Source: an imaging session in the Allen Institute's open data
# Inhibitory neurons in visual cortex keep signalling a picture that is not moving

A grating that stands still for seven seconds might be expected to fade from visual cortex, and inhibitory neurons, which pool input from many neighbours, might be expected to blur what remains. In this mouse neither happened. More than half of 828 inhibitory neurons distinguished gratings of identical orientation, which should differ only in where their bars lay. The cells held the distinction for seconds, and for one pair of gratings their preferences formed a coarse map across the cortex.

Meanwhile the overall level of their activity did something quite different. When the grating turned and water was due, the population typically gave a brief burst, sank to about half its earlier signal, and took most of the interval to recover. The same cells thus carried two things at once: a steady pattern tied to the screen, and a shared swell that probably follows the animal's state.

## The circuit and the experiment

The upper layers of primary visual cortex contain several families of inhibitory neuron. Parvalbumin cells deliver fast inhibition near the cell bodies of excitatory neurons. Somatostatin cells inhibit dendrites. VIP cells mainly inhibit other inhibitory cells, and the neurogliaform cells common in layer 1 spread slow inhibition widely. Here all families were targeted together with the calcium indicator jGCaMP8s, so any family name given to a cell below is a guess.

The cells lay in a column 400 µm wide, imaged at eight depths from 39 to 310 µm, about 11 times a second. Activity is given as ΔF/F, the fractional rise of fluorescence above a cell's baseline. The neuropil, the mesh of inhibitory axons and dendrites between cell bodies, gave a second signal.

The mouse, a five-month-old female, was at the first stage of learning a change-detection task. In this 15-minute stage a static, full-field grating turns by 90° and water arrives whatever the animal does (Garrett et al., 2020, eLife). The grating changed 118 times, every 5.8 to 11.3 s, among four angles. These form two pairs of twins: 0° and 180° share one orientation, and 90° and 270° share the other. A half turn can only shift the bars of a static grating, and I assume it roughly swapped light and dark.

The mouse licked within a second of 114 changes. When she was not already licking, she started after a median of 0.33 s, and she got no faster over the session. She may have been answering the water as much as the picture. No measure of running or pupil size was available, and water times are assumed from the protocol.

## A standing pattern

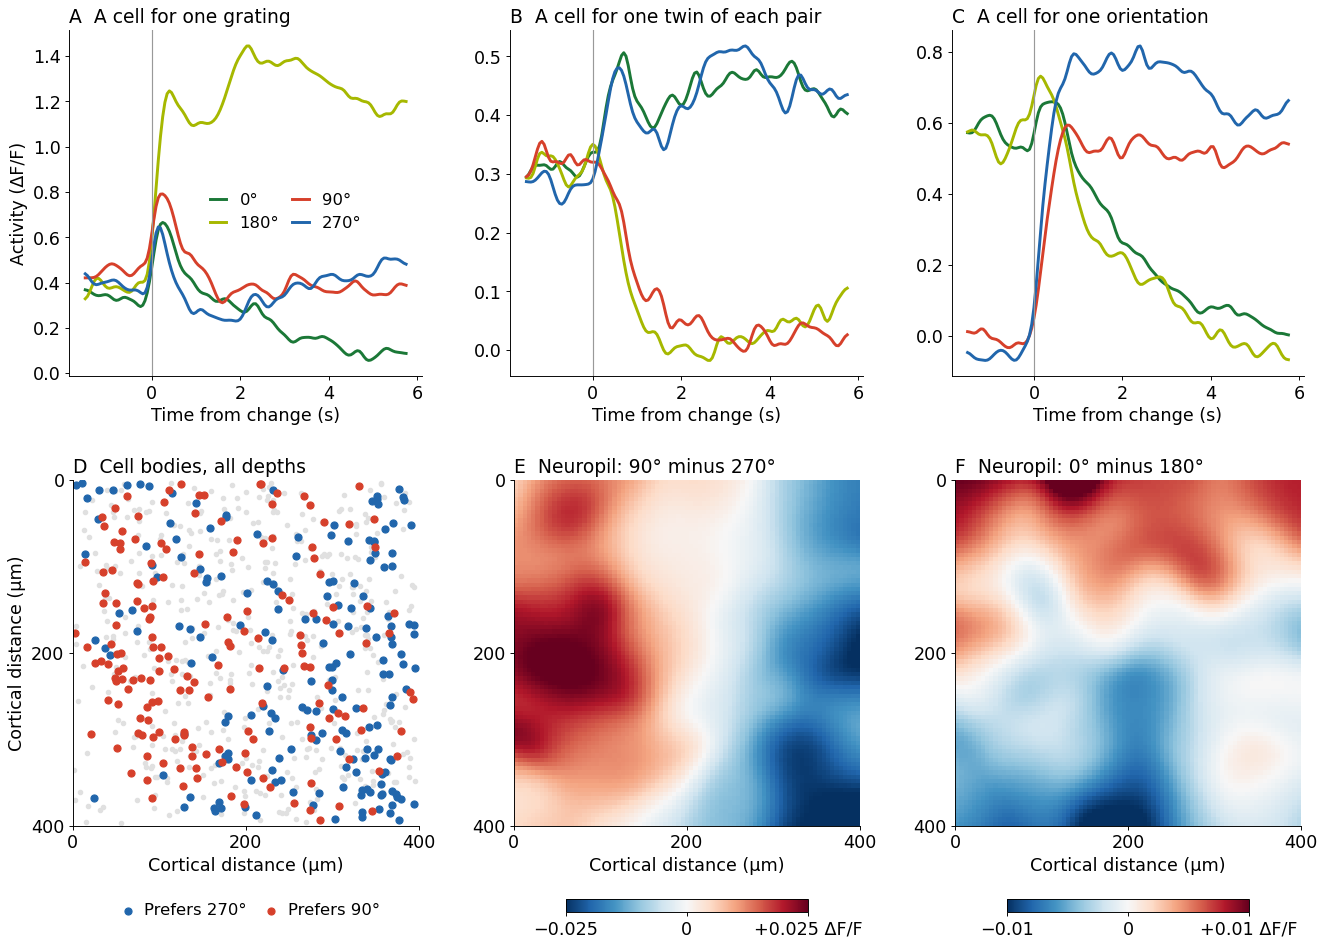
**1. Most cells tell twin gratings apart, and keep doing so.** Between 1.5 and 5 s after a change, 478 cells (58%) distinguished the twins of at least one pair, once the rise and fall shared by the whole population is allowed for. Without that allowance 301 did. Shuffling the twins' labels typically left none. The 90° and 270° twins separated 359 cells, and the 0° and 180° twins 232. Orientation itself separated 342, so bar position mattered to about as many cells as orientation did. The typical difference between twins in a selective cell was 0.12 ΔF/F.

Panels A to C show three of the most selective cells. The first held 1.32 ΔF/F for the 180° grating and 0.19 for its twin. The second held 0.45 for both 0° and 270°, and almost nothing for the other two. It ignored orientation entirely, as a cell reporting the brightness of one patch of screen would. The third preferred one orientation and accepted either twin.

The population identified which of the four gratings was showing on 96% of held-out trials at 0.25 to 0.75 s, and on 99% at 5 to 5.5 s, against 25% by chance. In cell bodies the difference between 90° and 270° more than doubled between the first second and the fifth. Some of that growth is probably calcium accumulating, since the neuropil had already reached about four fifths of its final difference in the first second. Neither signal faded.

The likely source is sustained input from the pathways that signal light and dark, perhaps refreshed by small eye movements. Which inhibitory cells are active in this patch of cortex therefore depends on the layout of the scene long after the scene has stopped changing.

**2. For one pair of twins, the preferences form a coarse map.** Among cells that distinguished 90° from 270°, 74% preferred 90° in the left third of the field and only 28% did in the right third (panel D). None of 1,000 shuffles gave so steep a gradient. It pointed the same way in both halves of the session, and within about 25° of the same direction at all six depths from 119 to 310 µm. It was clearest at 193 and 231 µm and weak in the top two planes.

The neuropil showed the same division more smoothly, with opposite poles about 300 µm apart (panel E). For the other pair of twins, whose bars run at right angles, the neuropil gradient was about a quarter as steep and was turned by 92°, give or take some 35° (panel F, on a finer colour scale). Such a turn is what one would expect if the bars were being projected onto the cortical map of visual space. Inhibitory cells that sum their neighbours' activity would lose orientation, which is finely intermingled in mice, but keep whatever their neighbourhood shares, such as lying under a dark bar. Mouse visual cortex also has patches dominated by responses to light or to dark (Tring et al., 2022, Nature Communications), and these could contribute. Receptive fields were not mapped here, so both explanations remain open.

The map has limits. Cell bodies showed no reliable gradient for 0° against 180°, although many were strongly selective. Even for the better pair, position explained only about 12% of the variation among cells, against about 60% in the neuropil. Three quarters of the cells' gradient survived subtracting the surrounding neuropil in full, but only about a third survived removing everything correlated with it. The number of selective cells barely changed under either test. A selective cell thus has a preference of its own, laid over a weaker local bias.

## What a change does to the population

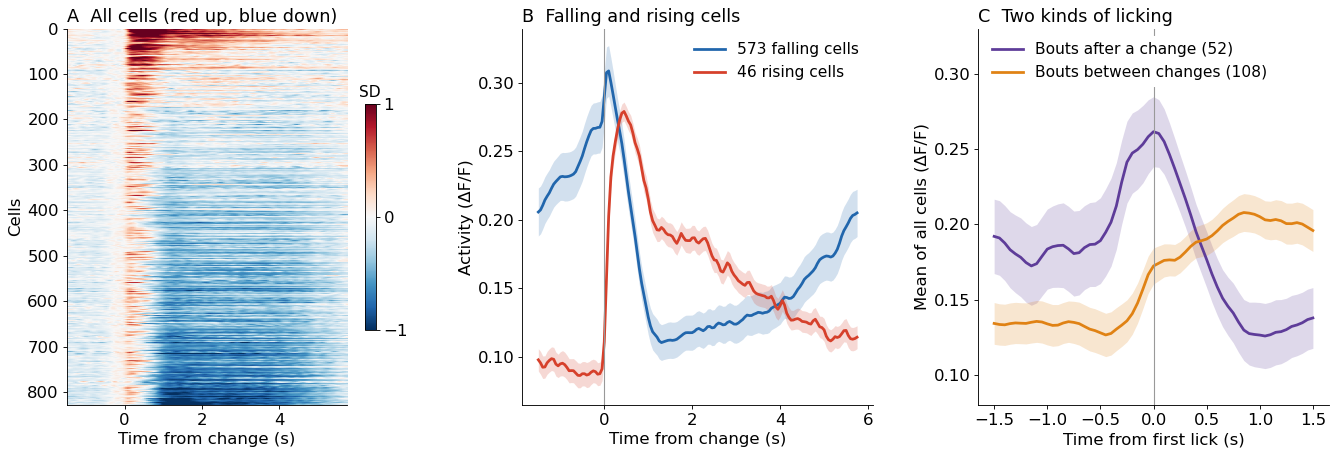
**3. Seven cells in ten go quieter, and licking alone does not explain it.** At 1.2 to 3 s after a change, 573 cells (69%) were less active than just before it (panels A and B). The mean of all cells fell from 0.22 to 0.12 ΔF/F, whereas at arbitrary times it moved by about 0.02 or less. It fell on 98 of the 118 changes, and the cells that fell most in the first half of the session did so again in the second (correlation 0.90). A general dimming of the tissue is unlikely, since 505 cells still fell with the neuropil fully subtracted.

The mouse was licking hard during the fall, but she also began 108 bouts, mostly much shorter, between changes, when no water was due. Mean activity rose by 0.07 across those bouts, about half of it the climb usual at that point in the interval. Across bouts following a change it fell by 0.06 (panel C). The two kinds of bout began at different levels, but from a matched level of 0.15 the population went to about 0.21 after a dry bout and 0.10 after a change. Even the longest dry bouts, the ones most like drinking, came with a rise, of 0.12. The cells distinguish the two occasions even though the tongue is at work in both.

Recovery was slow. In the 38 intervals longer than 8 s, activity climbed from 0.11 in the second second to 0.25 in the eighth. About three quarters of the climb came after the fifth second, as the next change was becoming due. This resembles anticipation, but the climb did not steepen over the session, and licking did not increase as the change approached. The fall was already present in the first ten changes. Ramps that reflect only recovery from the last stimulus have been described in naive mice (Huang et al., 2026, Science Advances), and this session cannot separate the two readings.

One shared fluctuation accounted for 36% of the variance in the cells' activity, and the cells that followed it most closely fell furthest. Running is known to activate VIP, somatostatin and parvalbumin cells during visual stimulation (Pakan et al., 2016, eLife). My guess is that the mouse stops moving to drink, withdrawing a common drive, and then gradually resumes. In keeping with this, from a given starting level the fall was deeper when she licked more. Reward activates most VIP cells during early learning of another task (Szadai et al., 2022, eLife), so a lasting reward signal might have been expected, but it did not dominate this mixed population. Because every change of picture was paired with water, vision may also contribute to the fall.

**4. A small group moves the other way.** Forty-six cells (6%) were still above their earlier level at 1.2 to 3 s. They peaked about 0.45 s after the change and declined over several seconds, roughly mirroring the majority (panel B). Late in the intervals they largely ignored the shared fluctuation, with a median correlation of 0.14 against 0.67 for the falling cells, though choosing cells that rise partly ensures this. Half of them were unusually quiet when the screen was blank and no water was due, compared with 7% of all cells. About half rose for only one orientation, so they seem to be driven more by the picture than by water or the animal's state.

They were commonest at two levels: eight in layer 1, at 39 µm, and fifteen at 271 µm. They made up 11% of cells at those depths and 4% elsewhere. The deep ones could be somatostatin cells, which respond strongly to large gratings (Bugeon et al., 2022, Nature) and inhibit the other families. If so, they could help cause the majority's fall. Their weak link to the shared fluctuation is not typical of somatostatin cells viewing gratings, however, and opposite time courses do not prove a connection.

One layer 1 cell outside this group was an almost pure signal of change. It jumped by 0.35 to 0.43 ΔF/F whichever grating appeared, fell back within about two seconds, and moved by only 0.02 during dry licking. It also responded strongly to the first grating, without any licking, which suggests a visual origin.

## The first quarter of a second

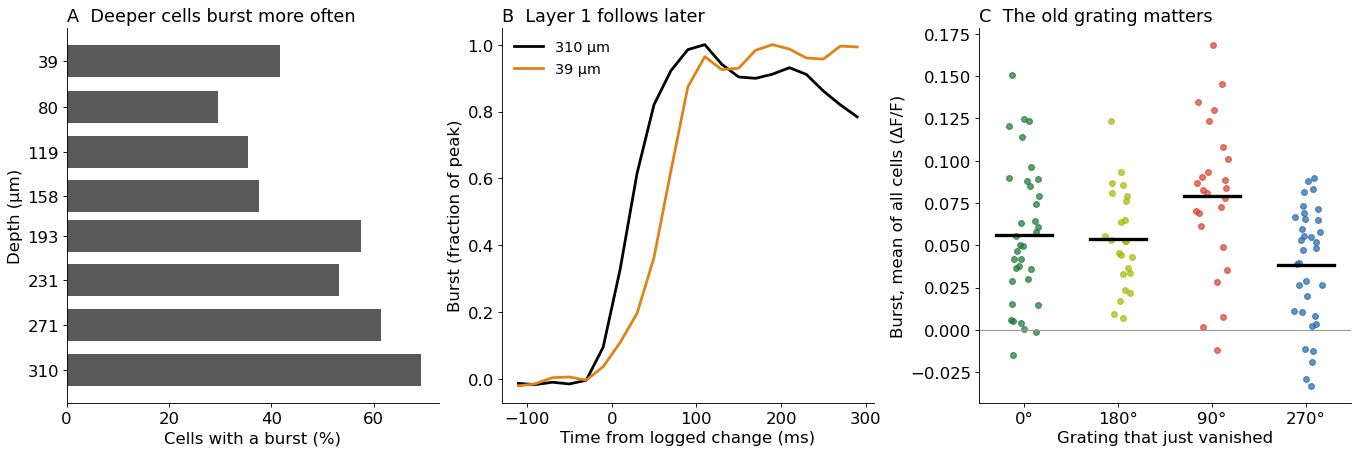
**5. The burst is commonest at depth and reaches layer 1 late.** Within a quarter of a second of a change, before the usual first lick, 407 cells (49%) gave a quick rise. They made up 60% of cells in the four deeper planes and 36% in the four shallower ones (panel A). With the neuropil fully subtracted the figures were 43% and 24%, so the count is sensitive to contamination but the depth difference remains. The deeper four were imaged with a separate, stronger beam, which may exaggerate the step, although it held among equally noisy cells. Of the bursting cells, 228 went on to fall below their starting level. Whether such a cell counts as excited or suppressed depends on when one looks.

The top and bottom planes were scanned at the same instant, which allows a fine comparison. Responding cells in layer 1 reached half their peak 45 ms after those at 310 µm (95% interval about 20 to 65 ms; panel B). The rising cells of finding 4 reached half their peak 67 ms after the cells that burst and then fell. Only such differences are trustworthy. The earliest signals began within about 20 ms of the logged change, too soon for vision, so the logged times are probably off by some tens of milliseconds.

The order fits feedforward excitation recruiting fast inhibitory cells first, with layer 1 and the sustained cells following. It was not a simple upward wave: cells at 158 and 193 µm were the earliest, about 30 ms ahead of those at 271 µm. Nor was the lag peculiar to a change, since the layer 1 neuropil trailed the deepest plane by 15 to 30 ms between changes too. Cell type may matter as much as depth, and differences in calcium handling could add to the lags.

**6. The vanished grating affects the size of the burst, but leaves little memory.** The population's burst was twice as large when the 90° grating disappeared as when its twin did: 0.079 against 0.038 ΔF/F, over 25 and 34 changes (p = 0.0003; panel C). The difference appeared in both halves of the session, in the neuropil, and in cells with no sustained preference between the two. It remained after allowing for prior activity, prior licking and the identity of the new grating. It was less clear in firing inferred from the calcium signal. The other pair of twins made no difference (0.056 and 0.053), nor did the length of the preceding wait. In all, the old grating accounted for about 13% of the variation in burst size.

A change probably acts locally as a set of patches turning lighter or darker, and the old grating determines which patches do which. Adaptation may add to this.

The old grating also seemed to linger. Two seconds after it had gone, cell bodies still revealed which twin it had been on 80% and 97% of trials for the two pairs. This is probably not a memory. For the better pair, the old pattern took 0.8 s to halve in cell bodies but only about 0.1 s in the neuropil, and it all but vanished at once from inferred firing. The circuit appears to replace its picture promptly while calcium drains slowly from the cell bodies.

## Cells that prefer an empty screen

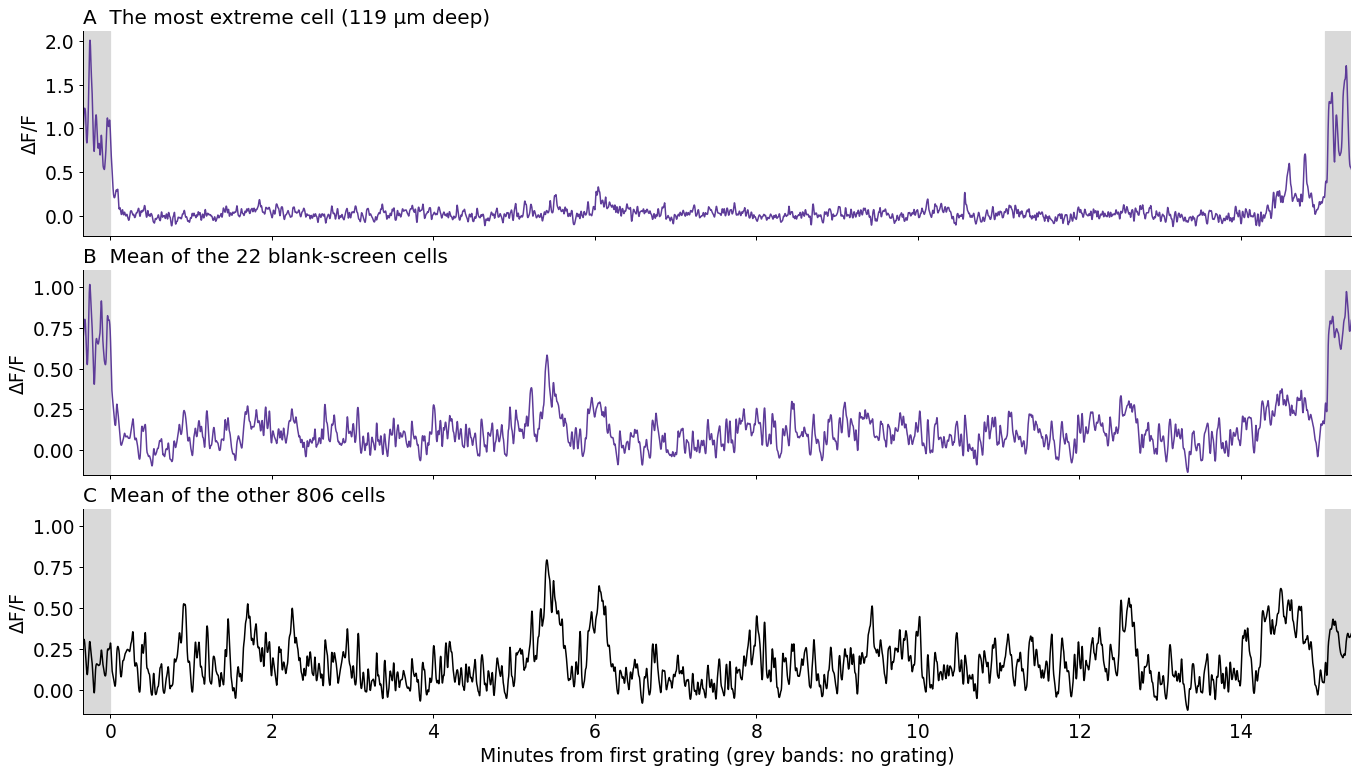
**7. Twenty-two cells were held down for the whole 15 minutes.** The recording included about 20 s without a grating at each end. Twenty-two cells (2.7%) were more active in both blank periods than in any stretch of similar length during the task. Pairs of stretches drawn from within the task typically produced no such cells, and never more than six. The group averaged 0.70 ΔF/F before the gratings, 0.11 during them and 0.75 afterwards. The most extreme cell went from 1.03 to 0.03 and back to 1.06. The group's signal halved within a second of the first grating. It recovered about 2.5 s after the last one ended, at a moment when the rest of the population also rose.

Their return at the end rules out bleaching or a steady drift of focus. The group did follow the shared fluctuation during the task (correlation 0.85), but arousal alone is a poor explanation. The other cells were about equally active in the opening blank and the task (0.17 and 0.16). They rose to 0.31 in the closing blank, but when they reached that level during gratings, the 22 cells managed only 0.19.

Seventeen of the 22 lay between 119 and 231 µm, depths that held half of all cells. Two known families fit: VIP cells, many of which are suppressed by high contrast (Millman et al., 2020, eLife), and Sncg cells, which are increasingly suppressed by larger gratings (Bugeon et al., 2022). Steady inhibition from grating-driven neighbours is a plausible mechanism. The evidence rests on just two blank periods, which also lacked water.

## What this adds up to

In this one mouse, at the start of training, inhibitory neurons already carried a detailed and lasting signal of what was on the screen. Nothing in these 15 minutes requires learning to explain it. Later stages of the task put blank gaps between brief pictures. On the evidence here, that alone could release the blank-screen cells and interrupt the standing pattern, so some differences between naive and trained inhibitory circuits may come from the change of stimulus.

